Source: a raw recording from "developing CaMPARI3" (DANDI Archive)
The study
CaMPARI is a fluorescent calcium sensor that violet light converts permanently from green to red while calcium is high. Its fluorescence also dims reversibly on binding calcium, opposite in sign to GCaMP. To develop CaMPARI3, candidate variants and CaMPARI1 were expressed in mice with viral vectors and compared by two-photon imaging of the living visual cortex.

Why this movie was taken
To record CaMPARI1 variant 10 during visual stimulation (type and timing not stored). Mouse phpV10-4, age P60, received a PHP.N-capsid virus retro-orbitally. Excitation 950 nm; depth 180 µm by the recording's name. Left: fluorescence, fixed contrast; active neurons should darken. Right: same area, fall below each pixel's 85th percentile in noise units (1 black, 10 white); a calcium rise should lighten. Faint flickering mottle is noise; movement, bleaching, stray light or vessel shadows can also show. The clip runs 0-59.6 s, 150 frames 0.4 s apart, each averaging 12 raw frames, smoothed in time and space. It is a 172x172-pixel crop enlarged twofold, no scale; crop and excerpt were chosen using the authors' traces, so not a random sample. No motion or bleaching correction is stated.

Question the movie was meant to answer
Does fluorescence change locally during the recording, and if so where, when and in which direction?

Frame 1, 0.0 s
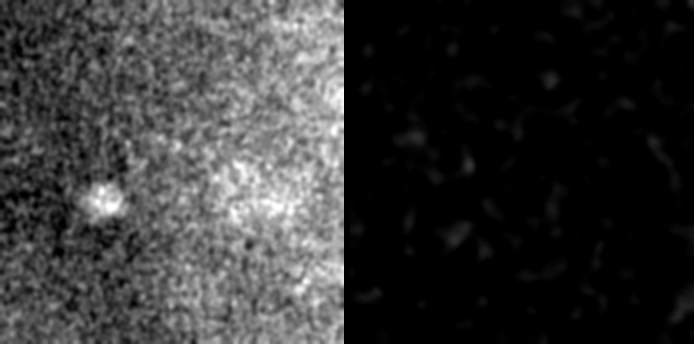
This is living mouse visual cortex, probably layer 2/3 given the 180 µm depth, where cells carry CaMPARI1 delivered through the bloodstream by a virus. When a neuron fires, voltage-gated channels and synaptic receptors admit calcium. Calcium-loaded calmodulin in the sensor then binds its partner peptide, and fluorescence dims until pumps and exchangers clear the calcium. Only violet light would make the record permanent, and none is described here, so this recording tests the fast, reversible dimming during visual stimulation.

At this moment the tissue looks close to its bright, low-calcium reference. One compact body stands out from dim surroundings, probably the soma of a well-expressing neuron. A broader, ill-defined bright patch lies apart from it and may be a larger or out-of-focus cell, or several overlapping processes; the close-up resolves no membrane or nucleus within it. The graded glow across the rest probably comes from sensor in densely packed dendrites and axons, although uneven illumination or expression could add to it. The map of dimming holds only scattered faint flecks at the level of noise, and neither bright structure shows a coherent calcium rise. Brightness alone reflects sensor amount and focus as well as calcium, so activity must be judged from change over time.

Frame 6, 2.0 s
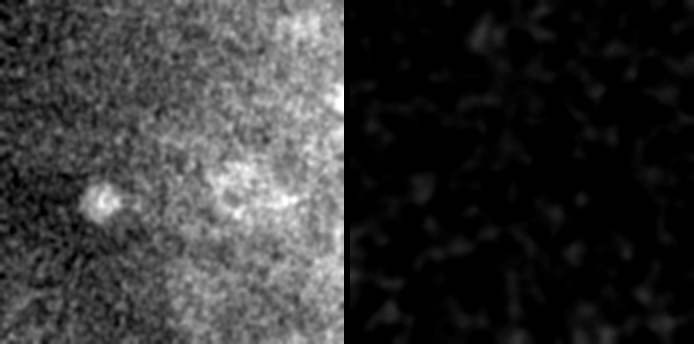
The whole labelled tissue dims slightly between 0.4 and 1.6 s and then holds that level, with no calcium rise confined to one neuron. The compact soma loses a little brightness along with its surroundings, and the dimming map gains scattered mottle over the whole area that fills no cell outline. Calcium entering many axons and dendrites together would darken sensor-rich neuropil this way, but a small drop in stray light or excitation would do the same, so no activity can be assigned. Any calcium entering either cell with a few spikes is too small or too brief to stand out after 0.4 s averaging.

The broader patch now looks more like a bright rim around a small darker centre, with an extension to one side. This could be a second soma whose cytoplasm holds the sensor while its nucleus holds less, as neurons look in other recordings of this sensor. The rim emerges only at the end, so a small movement, focus change or noise explains it better than calcium. A dim centre present only now is not evidence of activity.

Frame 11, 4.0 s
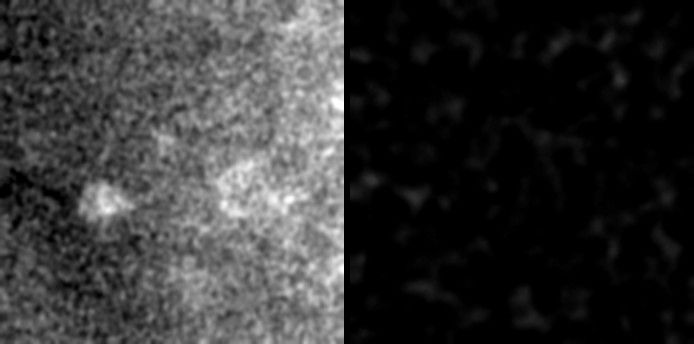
The tissue stays in the weakly dimmed state it entered about 1 s into the recording, and still no calcium rise belongs to one neuron. The dimming map keeps its faint, changing flecks across the whole area, with none filling a cell outline. A lasting, uniform loss suits a change in light reaching the detector as well as it suits calcium spread through the neuropil.

The broader patch has kept its bright rim and darker centre for most of these two seconds, which supports a soma with sensor in its cytoplasm and less in its nucleus, although the brightest part of the rim still shifts between frames and the dip at its centre is shallow. The bright extension beside it could be a proximal dendrite or a neighbouring process.

The compact soma changes from round to slightly tapered on the side facing this cell, probably because the base of a thin process there becomes easier to see above the noise or comes slightly better into focus. Calcium binding would darken the soma, not reshape it, so this is not evidence of firing.

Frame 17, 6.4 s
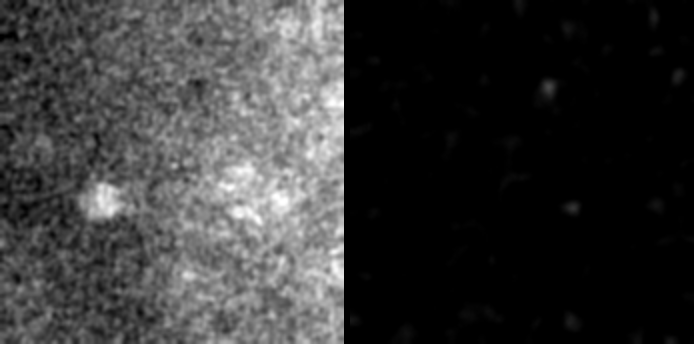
The whole tissue brightens back to its earlier level between 4.4 and 5.2 s, ending a shared dimming that lasted about 4 s, and neither bright neuron shows a calcium rise that fills a cell. The dimming map empties at the same time. Such an abrupt, uniform return would suit a change in stray or excitation light, although calcium clearing from many processes at once is not excluded.

Two small foci emerge from 5.6 s. One lies in dim neuropil above the broader cell, where a tiny dark spot develops; the other sits within that cell. Both are weak and much smaller than a soma, and smoothing can carry noise across frames, so a local calcium signal in a process is possible but unsupported.

Slight tissue or focus movement, or noise, explains the other changes better. A short process between the cells fades by about 6 s with no matching dimming signal, and the compact soma loses its taper while staying bright. The broader cell's rim breaks into separate patches, which weakens my earlier reading of a soma around a dark nucleus; overlapping processes again become plausible.

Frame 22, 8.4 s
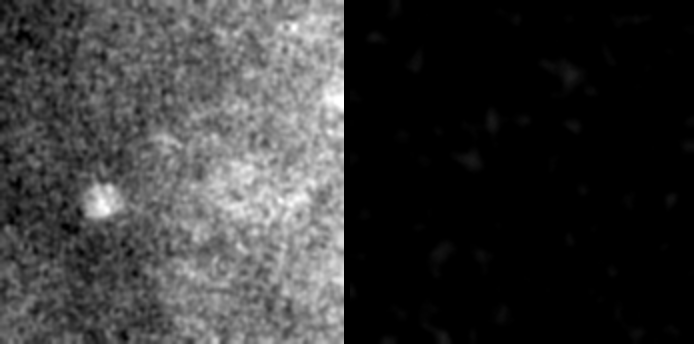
The neurons stay at low-calcium baseline and the tissue holds its bright level, while the two small foci noted at 5.6 s fade by about 7.2 s. They never spread into a cell outline, so noise carried across frames is the likeliest account, although a brief calcium signal in a thin process cannot be excluded. The dimming map is almost empty at 7.6 s; the faint flecks that return lie elsewhere and again match no cell.

The broader cell's separate bright patches soften into one diffuse glow from about 7.2 s. A calcium rise would also darken them, but no matching dimming signal appears there, so this is probably a focus change or noise averaging out. Its soma identity remains unsettled. The short process between and above the two cells that faded near 6 s reappears at 8.0–8.4 s as a curved strand, so it is probably one stretch of dendrite or axon whose visibility varies with focus and noise. It brightens, opposite to what calcium entry would do. The compact soma remains bright and round, giving no sign of firing.

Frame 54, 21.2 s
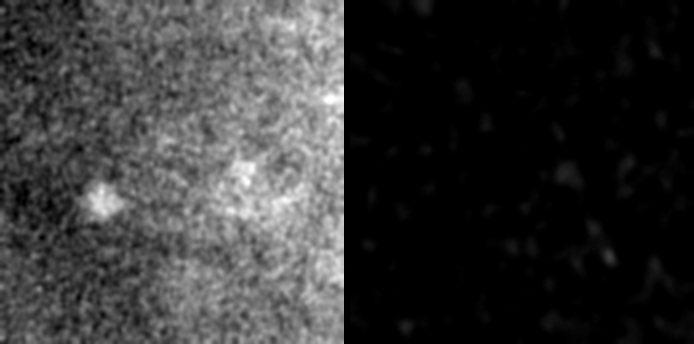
The compact neuron gives the first candidate calcium rise that fills a cell, but a blur across the tissue coincides with it. Its soma begins to darken at 15.2 s and by 16.0 s has lost about a quarter of its brightness above the surroundings, although the tissue as a whole is in a bright phase. At 16.0 s the dimming map shows a focus matching this soma while nearly everything else is quiet; by 16.8 s the focus has shrunk to one side. The soma is still roughly a tenth dim at 18.0 s and recovers fully only near 20.4 s. A fast fall and a recovery over seconds would fit a short spike burst, since purified CaMPARI1 releases calcium at about 0.3 per second (PMC6202339).

From 15.2 to 16.8 s, however, fine structure elsewhere also loses about a fifth of its contrast, more than at any earlier time: the neuropil strand fades, the broader cell loses its detail and its side farther from the soma darkens slightly. Movement or defocus therefore probably contributes to the soma's darkening. The soma remaining dim at 17.2–18.0 s, once the rest is nearly sharp again, leaves a calcium component possible. Whether the visual stimulus drove it is unknown.

The whole tissue also dims weakly from about 9 to 13 s and from 17 to 21 s, each time for about 4 s and as during the first seconds, pointing to a repeating shared change in light or neuropil calcium.

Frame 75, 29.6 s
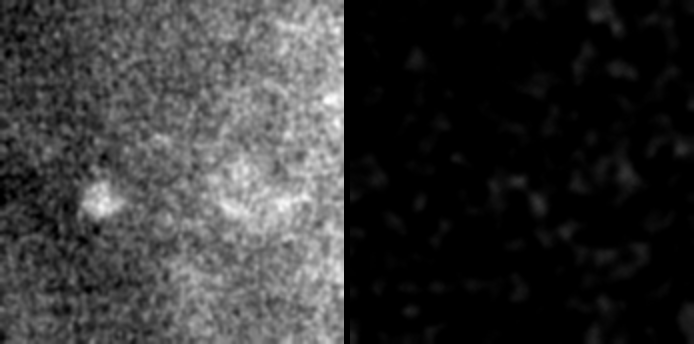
The labelled tissue goes through a weak, shared dimming, with no new calcium rise confined to one cell. The dimming map is nearly empty from 22.4 to 24.0 s, fills with faint mottle across the whole area from 25.6 to 28.0 s, then thins by 29.6 s. Synchronous calcium entry into many axons and dendrites, perhaps during a visual response, could darken the neuropil this way. A small change in brain position, excitation or stray light would also affect everything at once, and without stimulus timing these cannot be separated.

The compact neuron's soma is slightly duller at 26.8 s, when a mottle patch overlaps its upper part, and is bright again by 28.0 s. Similar patches lie elsewhere, so this is weaker evidence for firing than its isolated dimming at 16.0 s.

The broader cell shifts between a diffuse disc and separate bright patches along its lower edge without matching dimming, probably reflecting focus or noise. The recovery at 29.6 s argues against bleaching as the main cause.

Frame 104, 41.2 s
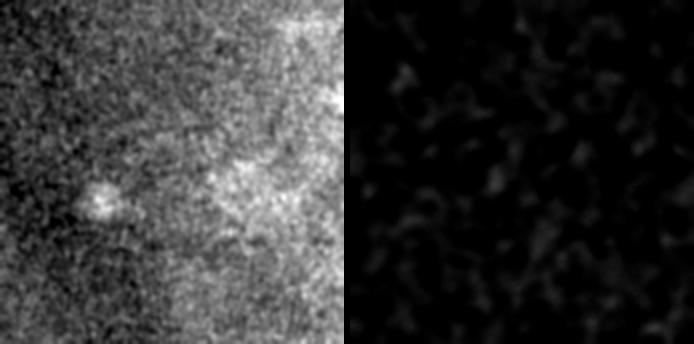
The labelled tissue repeats its weak shared dimming, still without a clear calcium rise that fills one cell. It darkens from about 33 to 36.5 s, brightens again near 37 s, stays bright to 40.4 s and begins to fall at 41.2 s; the mottle in the dimming map spreads and empties in step. With the earlier episodes, the shared change recurs every 8 s with roughly 4 s in each state, so noise cannot explain it. Repeated visual stimulation could drive calcium into many axons and dendrites together and darken the neuropil. Published recordings of this sensor in visual cortex used 4 s of drifting grating and then 4 or 8 s of gray screen (PMC9871923), so a stimulus cycle of this length is plausible, but screen light reaching the detector would follow the same rhythm.

The compact soma dims a little relative to its surroundings at 34.4–34.8 s, by about half as much as at 16.0 s, with only a small map patch over its lower part. This resembles the weak dip at 26.8 s and lies near the noise. Its duller look at 41.2 s mostly follows the shared fall. The broader cell still shifts between bright patches and a diffuse glow without a matching signal. Both cells are bright again at 39.2 s, so bleaching is at most slow.

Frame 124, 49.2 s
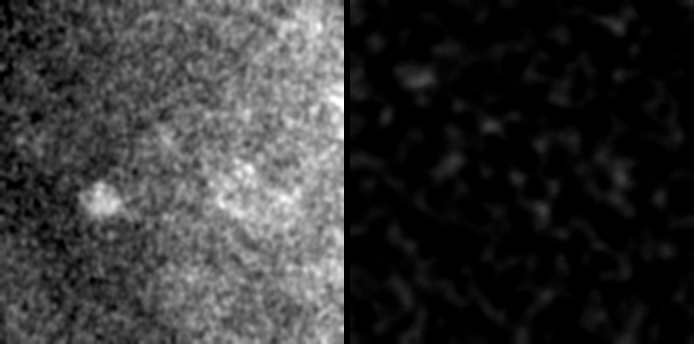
The tissue goes through another weak shared dimming, again without a calcium rise confined to one cell. The dimming map fills with mottle at 42.4–44.0 s, thins from 45.2 s, is nearly empty by 48.0 s and starts to return at 49.2 s, keeping the 8 s rhythm.

The compact soma still looks bright by eye, but it too falls in step with the tissue over the repeated cycles, by a few units comparable with the loss in its dim surroundings. Because it is so much brighter, that loss is hard to see and does not set it apart. Sparsely and densely labelled neuropil also lose nearly the same absolute amount. An additive drop in stray screen light would do this; a fall in excitation or calcium entry into sensor-rich neuropil should take more from brighter tissue. A small contribution from either is not excluded, and stimulus timing is missing. The soma's candidate response at 16.0 s is not repeated here, so reliable visual drive of this neuron is unsupported.

The broader cell briefly regains a rim around a darker centre at 45.2 s, which keeps a soma with little sensor in its nucleus possible. The strand in the neuropil comes and goes, probably through noise or small focus shifts.

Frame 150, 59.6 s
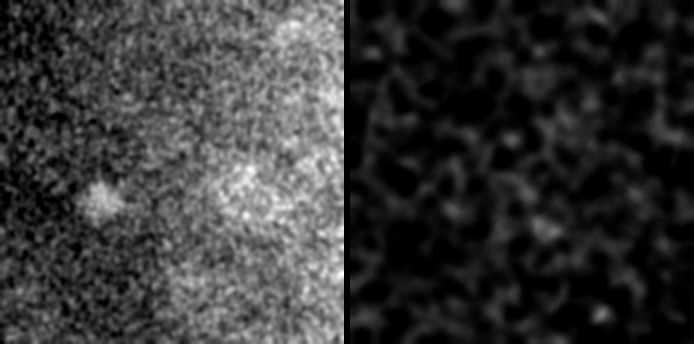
The tissue enters two more shared dimmings without a calcium rise that fills one cell. The dimming map fills with mottle at 50.8–52.8 s, nearly empties at 54.4–56.0 s and fills again at 58.0–59.6 s, extending the 8 s rhythm. Calcium entry into sensor-rich neuropil should give the strongest dimming where labelling is brightest, yet bright and dim neuropil lose nearly equal absolute amounts over the repeated cycles. This favours a cyclic loss of stray screen light, although weak visually driven neuropil activity remains possible.

The mottle is denser than in earlier episodes, but the cycle itself has not grown: a slow fall in fluorescence through the minute, probably mild bleaching or drift, adds to each later dimming, and reduced time-smoothing coarsens the last frames. The fall therefore does not mean neurons became more active.

The compact soma stays bright through most of both episodes and is only slightly duller at 58.0–59.6 s, along with the tissue. Small foci beside the broader cell at 56.0 s and below it at 58.0–59.6 s could be processes, but none matches its outline.

Overall, the compact soma's dimming near 16.0 s remains the strongest candidate cellular response. It is not clearly repeated, not tied to a stimulus, and weakened by the loss of sharpness across the tissue at that moment.

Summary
In this visual cortex, neurons carry CaMPARI1 variant 10, delivered by a virus through the blood. Firing admits calcium, calmodulin in the sensor binds its partner peptide and fluorescence dims until pumps clear the calcium. No violet light is described, so only this reversible dimming is followed. The whole tissue alternates between a brighter and a slightly dimmer state every 8 s, about 4 s in each, from the first seconds to the end; the dim states fall near 1–5, 9–13, 17–21, 25–29, 33–37, 41–45, 49–53 and 57–60 s. Cells and neuropil, bright and dim alike, lose nearly the same amount, so stray screen light fits better than neuropil activity. Separately, the compact soma loses about a quarter of its brightness above the surroundings between 15.2 and 16.0 s and recovers by about 20.4 s, as a short spike burst could produce. Fine structure across the tissue blurs at the same moment, so movement or defocus probably contributes. Fluorescence also declines slowly, consistent with mild bleaching or drift.

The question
The movie answers this partly. One local change is a candidate: the compact soma darkens around 16.0 s, the direction expected for calcium, with a matching focus in the dimming map. It happens in a bright phase of the shared cycle, so that cycle does not cause it. The rest of the tissue loses about a fifth of its structural contrast from 15.6 to 16.4 s, the largest such loss in the clip, so part of the darkening is probably optical. The soma is still roughly a tenth dim at 17.2–18.0 s, when sharpness elsewhere has nearly returned, which leaves a calcium component possible. Weaker dips at 26.8 and 34.4–34.8 s are near the noise. The excerpt was chosen for its clearest dip, which also calls for caution. The broader cell shows no clear whole-cell dimming of its own. Other changes are tissue-wide, as at 41.2 and 59.6 s compared with 21.2 s. The kymograph crosses only dim neuropil and shows no clear rhythm. Without stimulus times, visual drive is unproven.

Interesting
First, the shared 8 s cycle. In comparable published recordings, a 4 s grating was followed by 4 or 8 s of gray screen (PMC9871923), and another recording from this mouse at 100 µm shows a weaker cycle of the same length. I am confident of the rhythm and fairly confident that it follows the stimulus cycle; stray light is likelier than calcium but unproven. Stimulus logs, a closed shutter and a calcium-insensitive fluorophore would separate them.

Second, the compact soma's dimming could be a spontaneous burst, a rare stimulus response, movement of the cell out of the plane, or a mixture. Its recovery over seconds suits purified CaMPARI1, which releases calcium at about 0.3 per second (PMC6202339), but this variant's kinetics are not given. Confidence is low. Tracking the unaveraged frames with a second, calcium-insensitive label, or simultaneous electrical recording, would decide.

Third, the broader cell sometimes shows a rim around a dark centre, as at 4.0 s, but averaged over the minute it is bright patches and strands, so it may be overlapping processes rather than one soma. The compact soma looks filled, whereas neurons in other recordings of this sensor often have dark nuclei. It may be cut through its cap, or the sensor may have entered its nucleus; with GCaMP, nuclear filling accompanies disturbed calcium-dependent signalling and shorter neurites (PMC5904127). Confidence is low; a z-stack with a nuclear marker would test it.

